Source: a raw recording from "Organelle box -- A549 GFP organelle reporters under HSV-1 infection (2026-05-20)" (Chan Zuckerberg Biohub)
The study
Live A549 human lung adenocarcinoma cells, each well carrying one GFP-tagged organelle marker, were left uninfected or infected with mCherry-tagged herpes simplex virus 1 (HSV-1) at MOI 3 and imaged every 3 h on a spinning-disk confocal.

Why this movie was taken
It is one field of the uninfected control, well A4, for the VPS35 marker (9 control fields; 16 infected fields in well B4). It was not chosen for any event and may be uneventful. Top left: GFP-VPS35 (retromer / endosomes), a maximum projection that may not span the cells' whole depth. Top right: label-free phase reconstructed from brightfield, one plane. Bottom left: the viral mCherry channel, one plane; no virus was added to this well. Bottom right: Hoechst (DNA), one plane. Seven frames, 0 to 18 h, timed from virus addition to the infected wells; later frames, with no cells in focus, were cut. 0.349 µm per pixel. Fluorescence is shown at gamma 0.7 with fixed contrast; the brightest parts can saturate. Bleaching, drift and focus are uncorrected. Cells can move, divide or detach unseen between frames. Fields of one well may overlap and are not independent replicates.

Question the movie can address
Without virus, how do the VPS35 signal, the nuclei and the cell layer look over 18 h, and does anything change?

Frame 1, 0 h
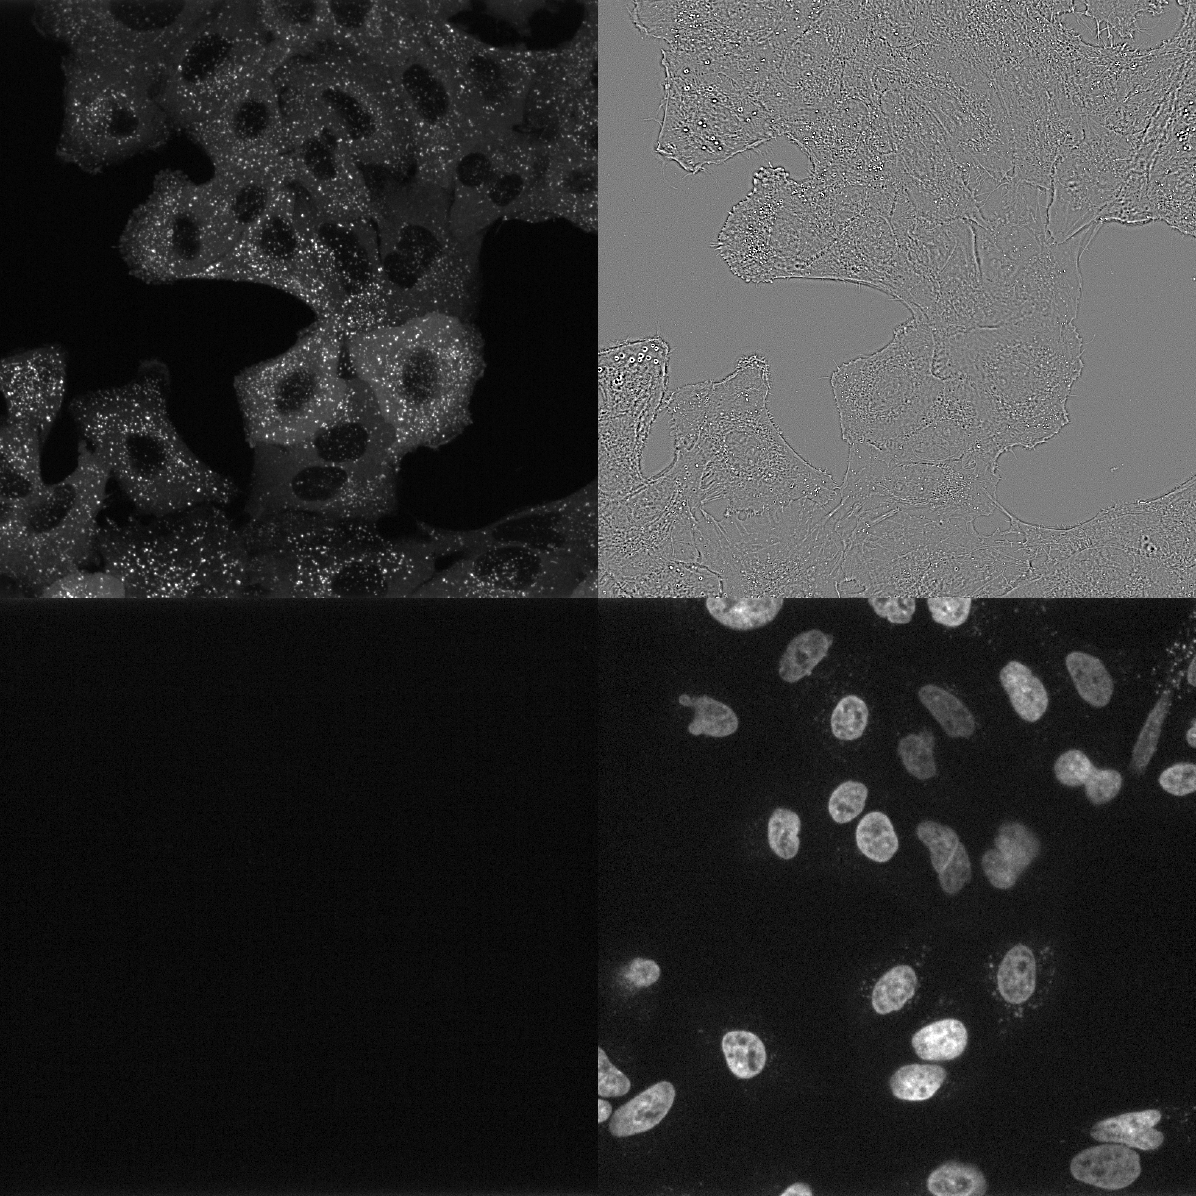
These uninfected A549 cells are sorting membrane cargo through a dispersed endosome network. VPS35 is the core scaffold of retromer, which is known to cycle between cytosol and endosomes, where it helps form tubules and vesicles that carry receptors to the trans-Golgi network or plasma membrane and so spares them from lysosomes. GFP-VPS35 shows both pools: bright puncta, presumably endosomes, throughout the cytoplasm, over a diffuse haze that is mostly excluded from nuclei. Haze and puncta vary between neighbours, probably through unequal expression of the tagged protein.

The cells form a spread, incomplete epithelial sheet. Some free borders are ruffled and probably protrusive, while smooth concave edges between anchored cells suggest contractile tension. Hoechst shows interphase chromatin with dark nucleoli and no clear mitotic figures. A few nuclei are lobed, creased or budded, and one closely apposed pair could be a binucleate cell or two neighbours. Faint Hoechst specks surround nuclei in some cells, perhaps dye trapped in acidic vesicles or mitochondrial DNA.

The mCherry channel is empty, as expected without virus. This field sets the baseline for judging HSV-1 effects: whether endosomes, nuclei and sheet change over 18 h through growth, migration or imaging stress alone.

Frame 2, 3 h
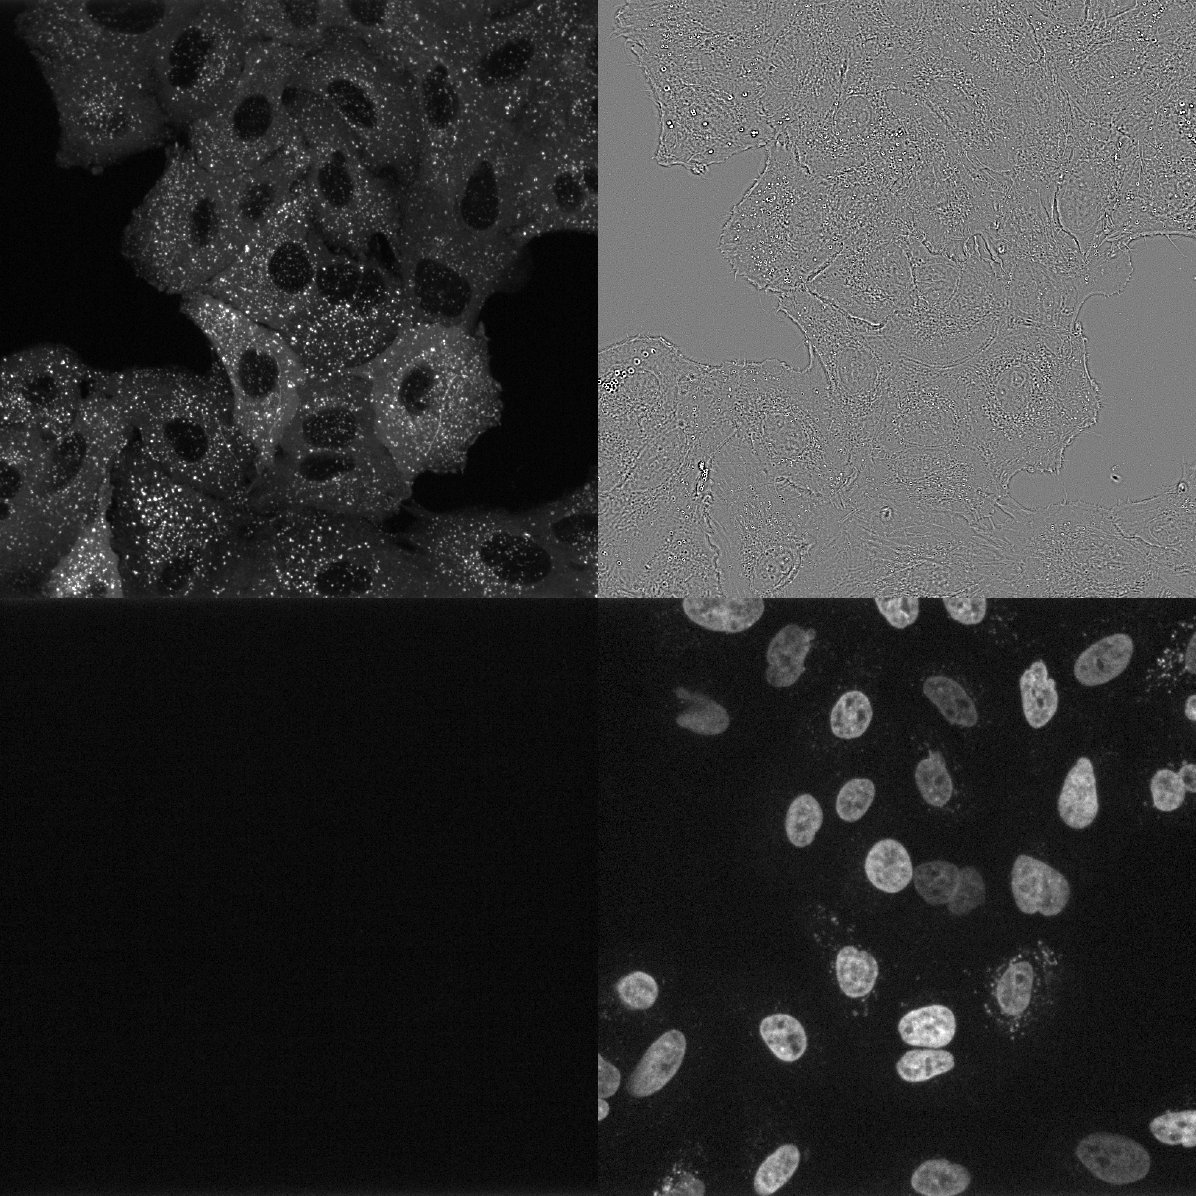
The uninfected sheet is closing its gaps by crawling and spreading. In the central gap, the cell with the strong VPS35 haze has changed from a broad polygon to an elongated, tapered shape, and cells on the opposite side have spread to meet it, so the cleft between them is gone. A thin, VPS35-poor lamella now bulges into the other large gap, probably pushed out by actin. I see no mitotic figures, so migration and spreading best explain the new cover, although a division could fit between frames.

VPS35 stays on scattered puncta even in the reshaped cell, so retromer endosomes appear to be retained as cells move. The close, similarly bright pair of nuclei has shifted and flattened together, which favours a binucleate cell but does not exclude neighbours. Perinuclear Hoechst specks are clearer in several cells, perhaps through continued dye uptake into acidic vesicles, though a focus shift could contribute. mCherry remains empty.

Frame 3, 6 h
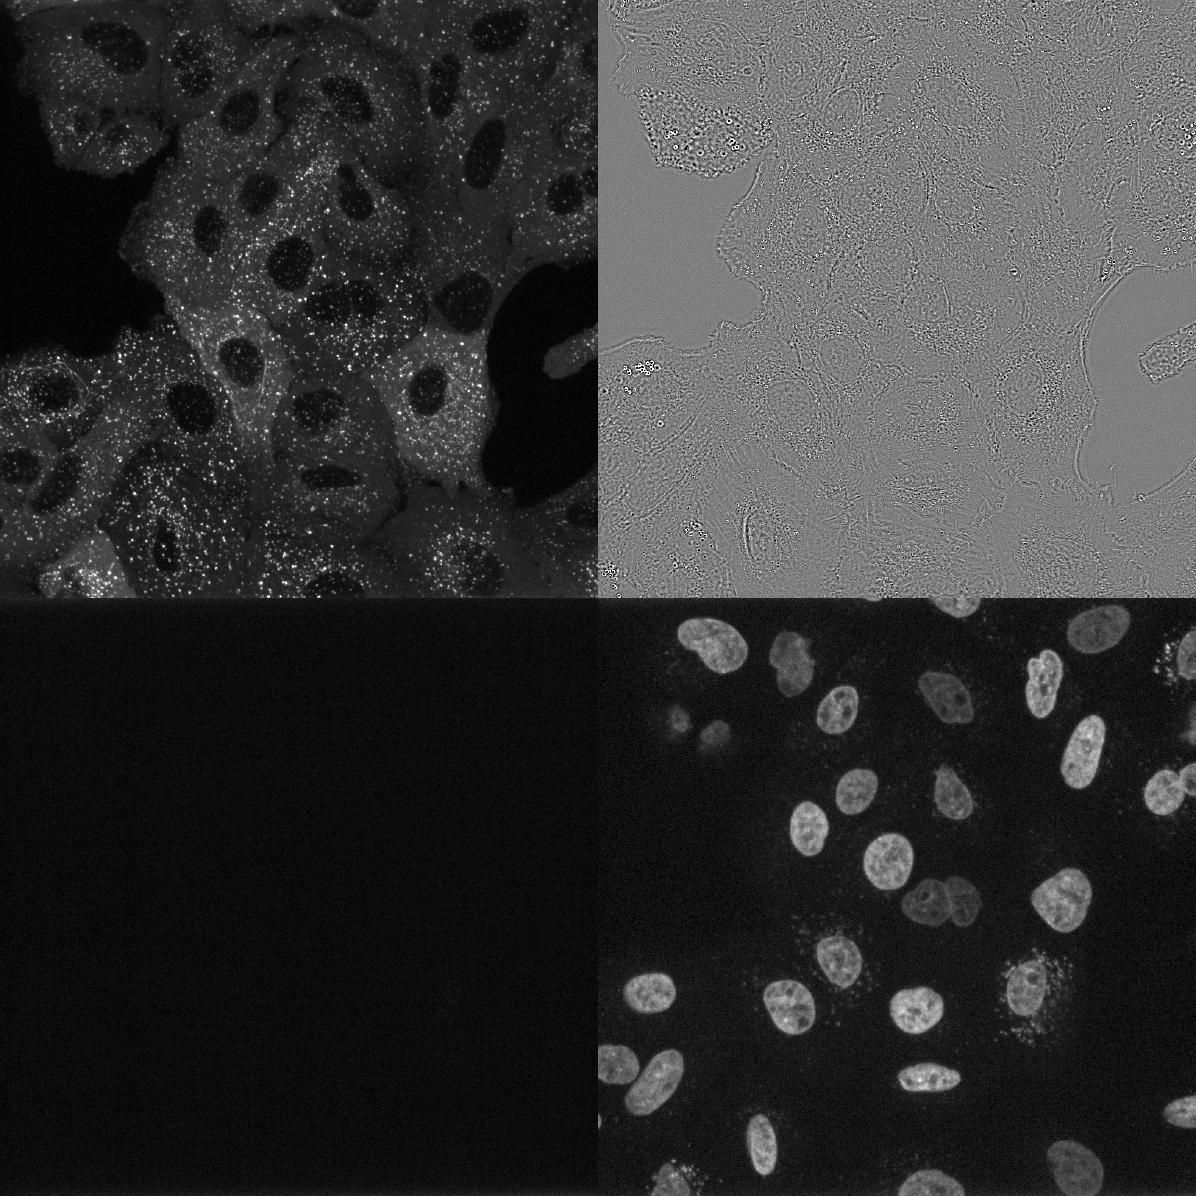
The uninfected sheet keeps remodelling, but its edges behave differently. Cells beside the larger lateral gap have advanced into it and joined along the cleft. At the opposite gap, the thin lamella has pulled back and the ragged border has become a smooth concave arc, probably as protrusion gave way to actomyosin tension. An elongated cell has come into view in that gap without visible contact with the sheet.

The bright paired nuclei have separated, so I would now favour two neighbours over the binucleate cell suggested earlier, although nuclei can also move apart in one cytoplasm.

One cell at the free edge now has strongly granular phase contrast, and its lobed nucleus appears as two small, dim bodies. Stress or early death is possible, but the chromatin is not brightly condensed, and one focal plane could simply be cutting through separate lobes.

VPS35 remains on scattered puncta, with no sheet-wide redistribution. Perinuclear Hoechst specks strengthen around two nuclei, consistent with continued dye accumulation.

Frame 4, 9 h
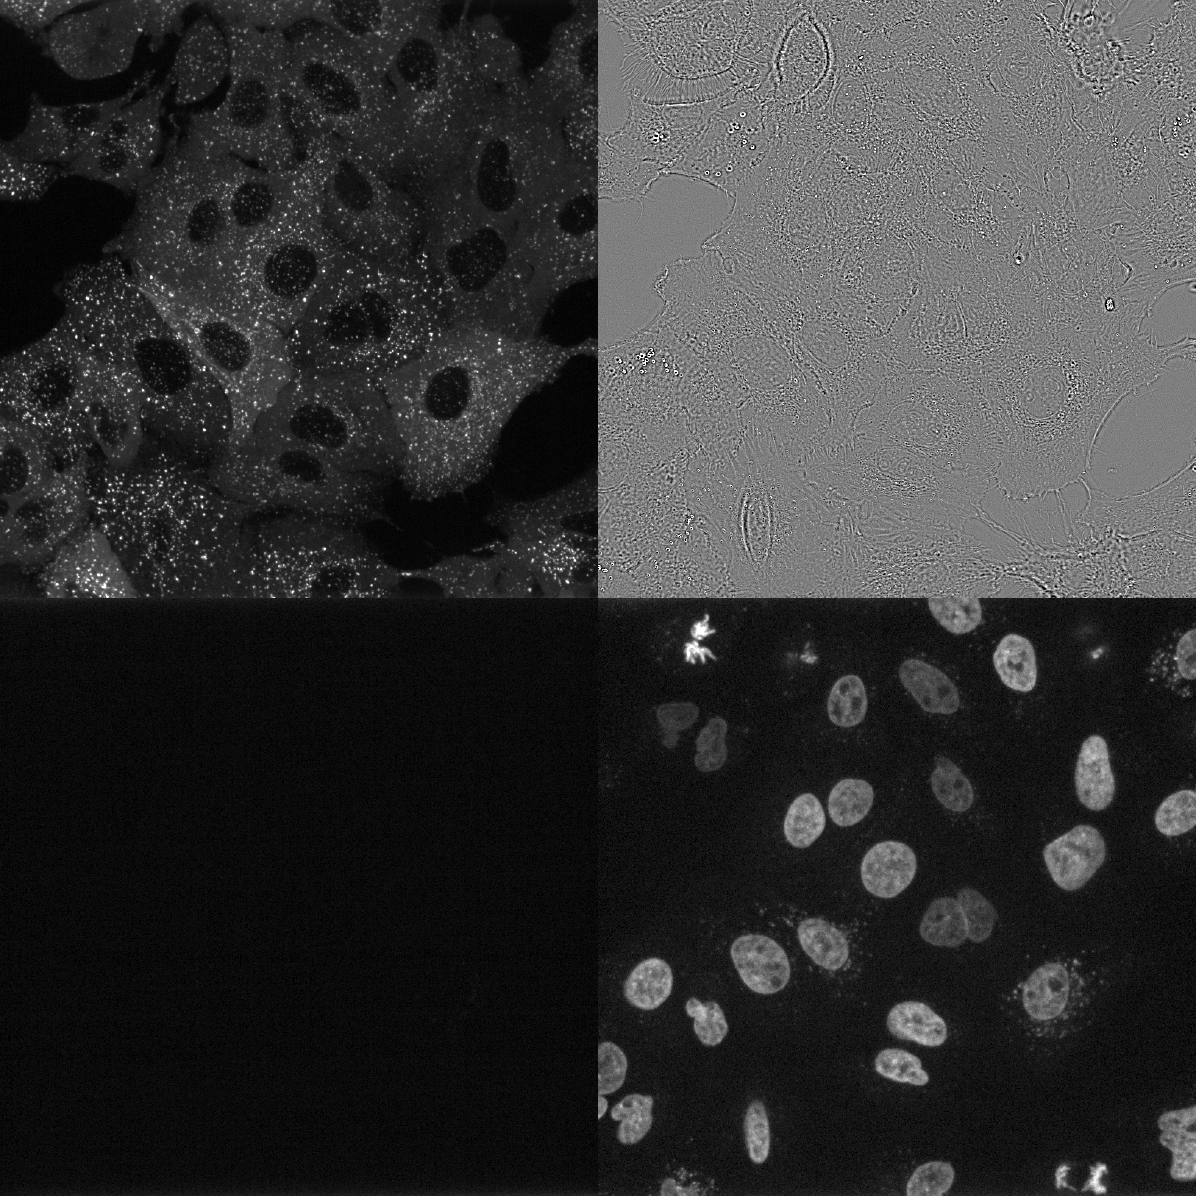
At least two uninfected cells are now dividing, the first clear mitoses in this field. Near the upper free edge, a cell holds bright, condensed chromosomes in two close clusters with splayed arms; prometaphase or early anaphase is possible. It has rounded, leaving fibre-like attachments, and its VPS35 haze no longer spares a nucleus, as expected once envelope breakdown mixes nuclear and cytosolic contents. At the lower edge, two separated chromatin masses fit anaphase. A new cleft beside that cell is bridged by thin strands, probably because mitotic rounding pulled it from its neighbours.

Two further rounded cells may also be in mitosis. A neighbouring oval, thick-edged cell has only dim Hoechst fragments in plane, and a rough-surfaced cell elsewhere shows only small condensed specks where an interphase nucleus lay 3 h before. In both, the VPS35 haze leaves no nuclear gap, which fits envelope breakdown with most chromosomes outside the Hoechst plane, although death is not excluded.

The granular edge cell has flattened and still shows its lobed nuclei, weakening the earlier suggestion of death. The strong-VPS35 cell has extended across the lateral gap. Interphase cells keep dispersed puncta. mCherry shows no infection-like fill, only very faint granules beside the nucleus of the strong-VPS35 cell, possibly autofluorescent lysosomal material.

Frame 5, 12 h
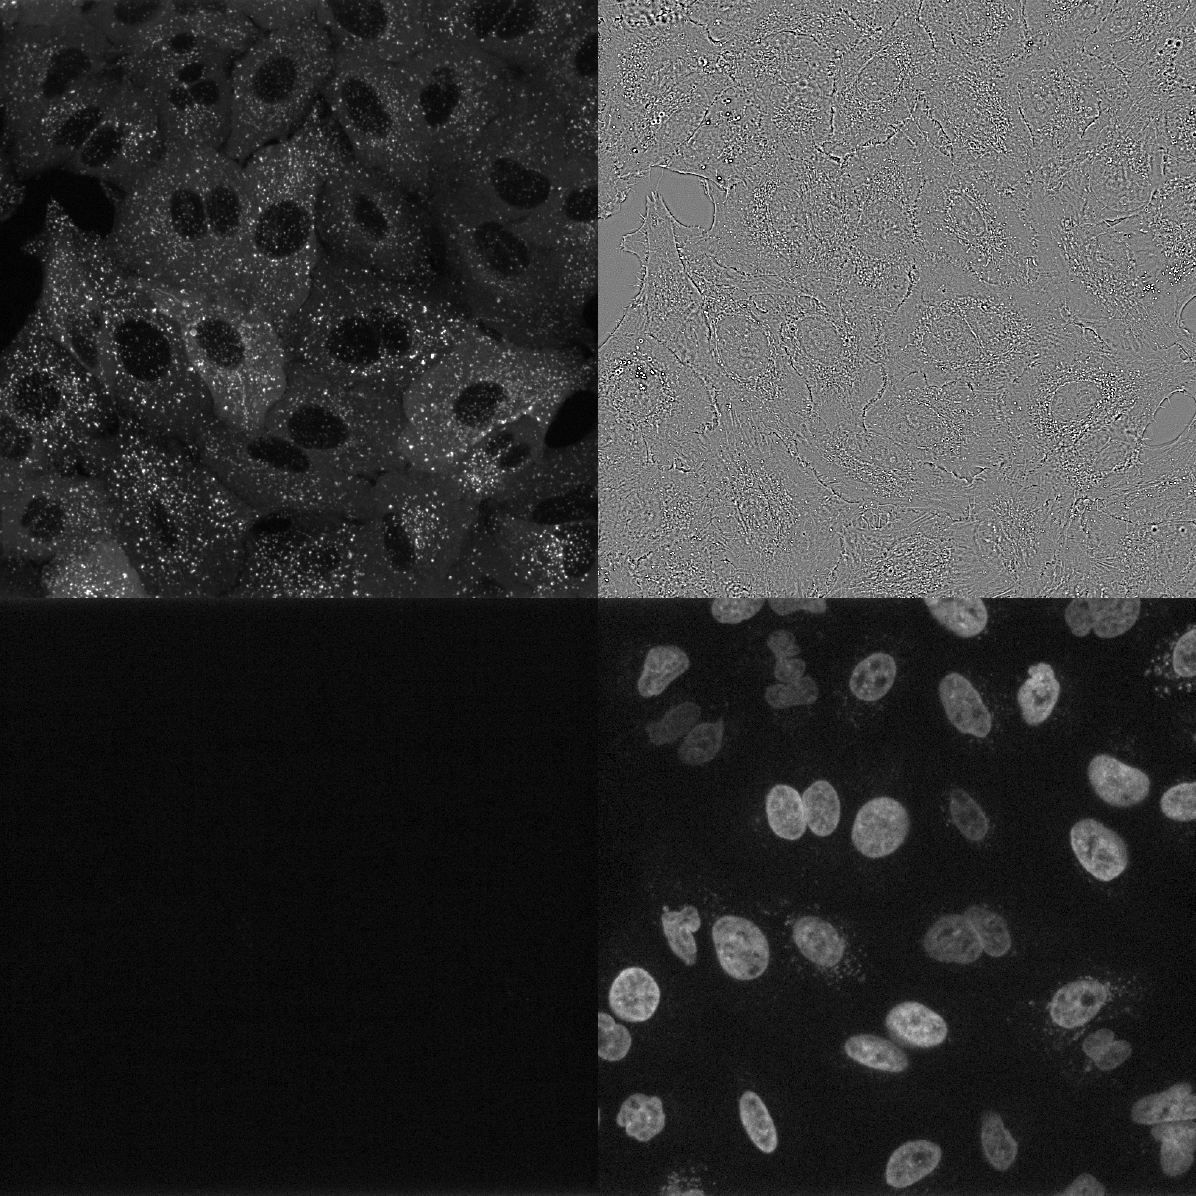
The uninfected cells have left mitosis and respread, so cells now cover about 97% of the field. No condensed chromosomes remain; interphase nuclei lie near both earlier mitoses, although 3 h gaps prevent certain lineage tracing. The oval, thick-edged cell has flattened, and several small, dim nuclear bodies now sit in VPS35-poor spaces at its site. This favours mitosis over death, probably with missegregation or slippage, though the nucleus there was already lobed at 6 h. Close to the rough-surfaced cell's former site lies a touching pair of interphase nuclei, so that cell too probably divided or slipped out of mitosis; the lobed nucleus nearby matches a neighbour seen earlier.

The strand-bridged cleft has closed, and a cell sends a pointed process into the narrowed gap opposite. A cell with a small, two-lobed nucleus has appeared, wedged against the strong-VPS35 cell; it probably migrated in. The bright paired nuclei touch again, but a faint phase-contrast line runs between them toward clefts at either side, so two neighbours remain likelier than one binucleate cell.

VPS35 puncta remain dispersed overall but cluster beside nuclei in some newly spread cells, perhaps as endosomes regroup around the microtubule-organising centre. mCherry shows no infection-like signal.

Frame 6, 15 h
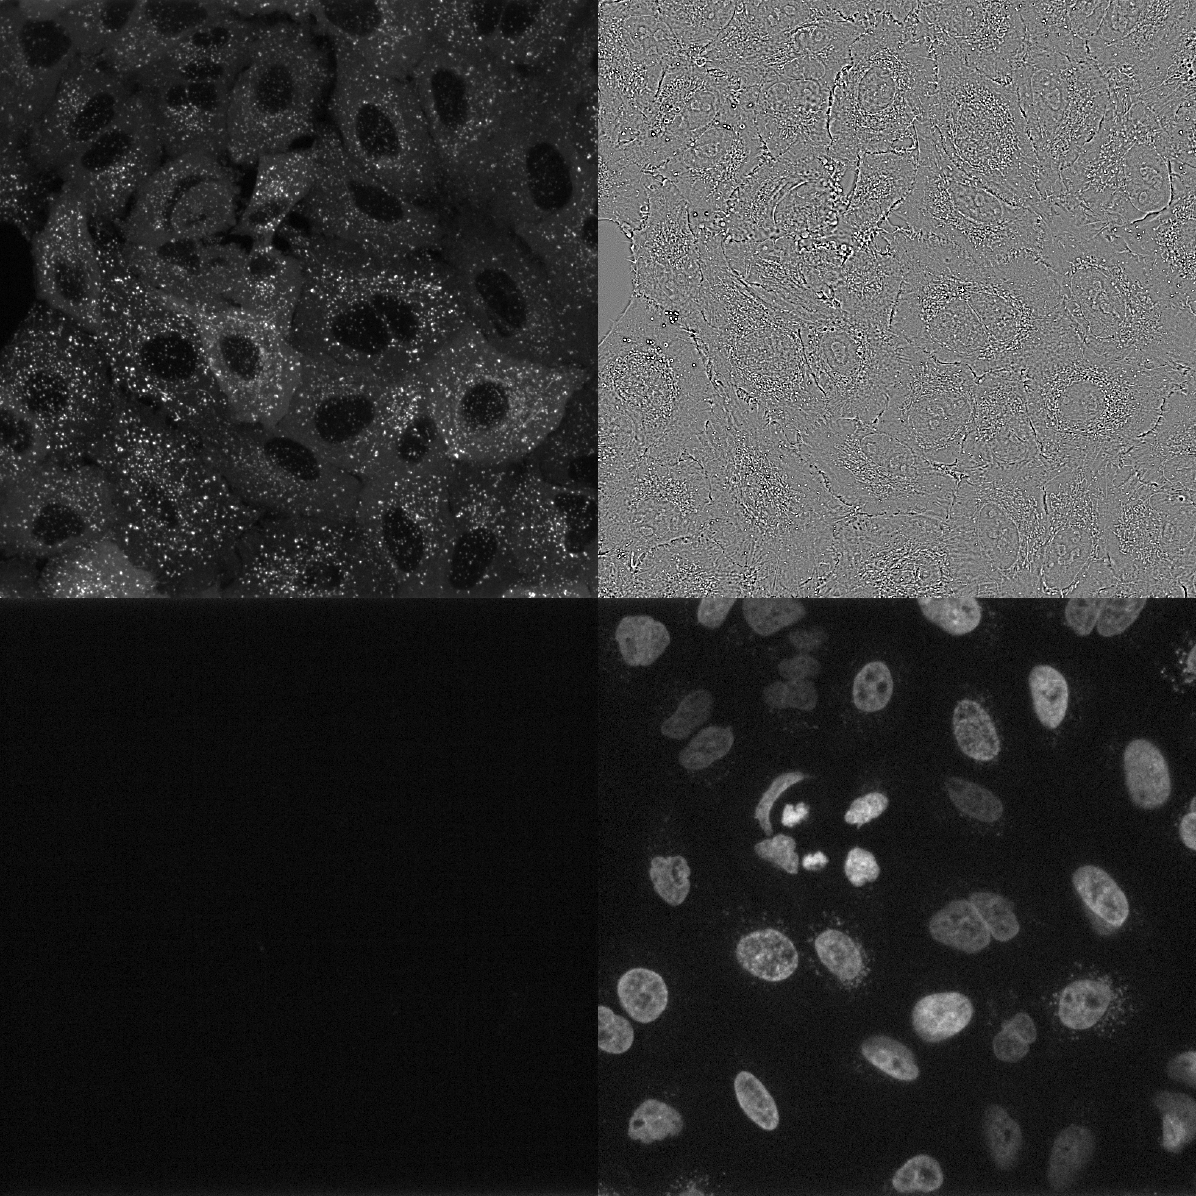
A cluster of central uninfected cells has passed through mitosis, and paired division of all three nuclei is the simplest account. The touching nuclear pair and the large round nucleus beside it are gone. At their site six smaller Hoechst bodies form two facing rows, making three side-by-side pairs, each about 18 to 20 µm apart. The pair nearest the round nucleus's site is similar in size and signal, as expected if that nucleus divided normally. The other four together hold about as much in-plane Hoechst signal as the earlier touching pair. Within them, two intensely condensed masses face each other while the crescent-shaped and triangular bodies have already decondensed. This difference in stage favours separate, slightly staggered divisions over one joint multipolar division of a binucleate cell, which one plane cannot exclude.

The crescent nucleus curves around a rounded, ring-edged body whose VPS35 haze surrounds a condensed mass. It is probably a daughter cell still rounded after anaphase and denting its neighbour, though an engulfed or dying cell is possible. Rough blebs and small clefts between these cells fit late division or death.

The earlier multilobed cell persists without visible collapse, so its abnormal nuclear state is at least temporarily tolerated. Cells have filled the gap at one side and narrowed the opposite one. VPS35 remains on dispersed puncta in interphase cells. mCherry shows only a few very faint granules, so these changes occur without detectable infection.

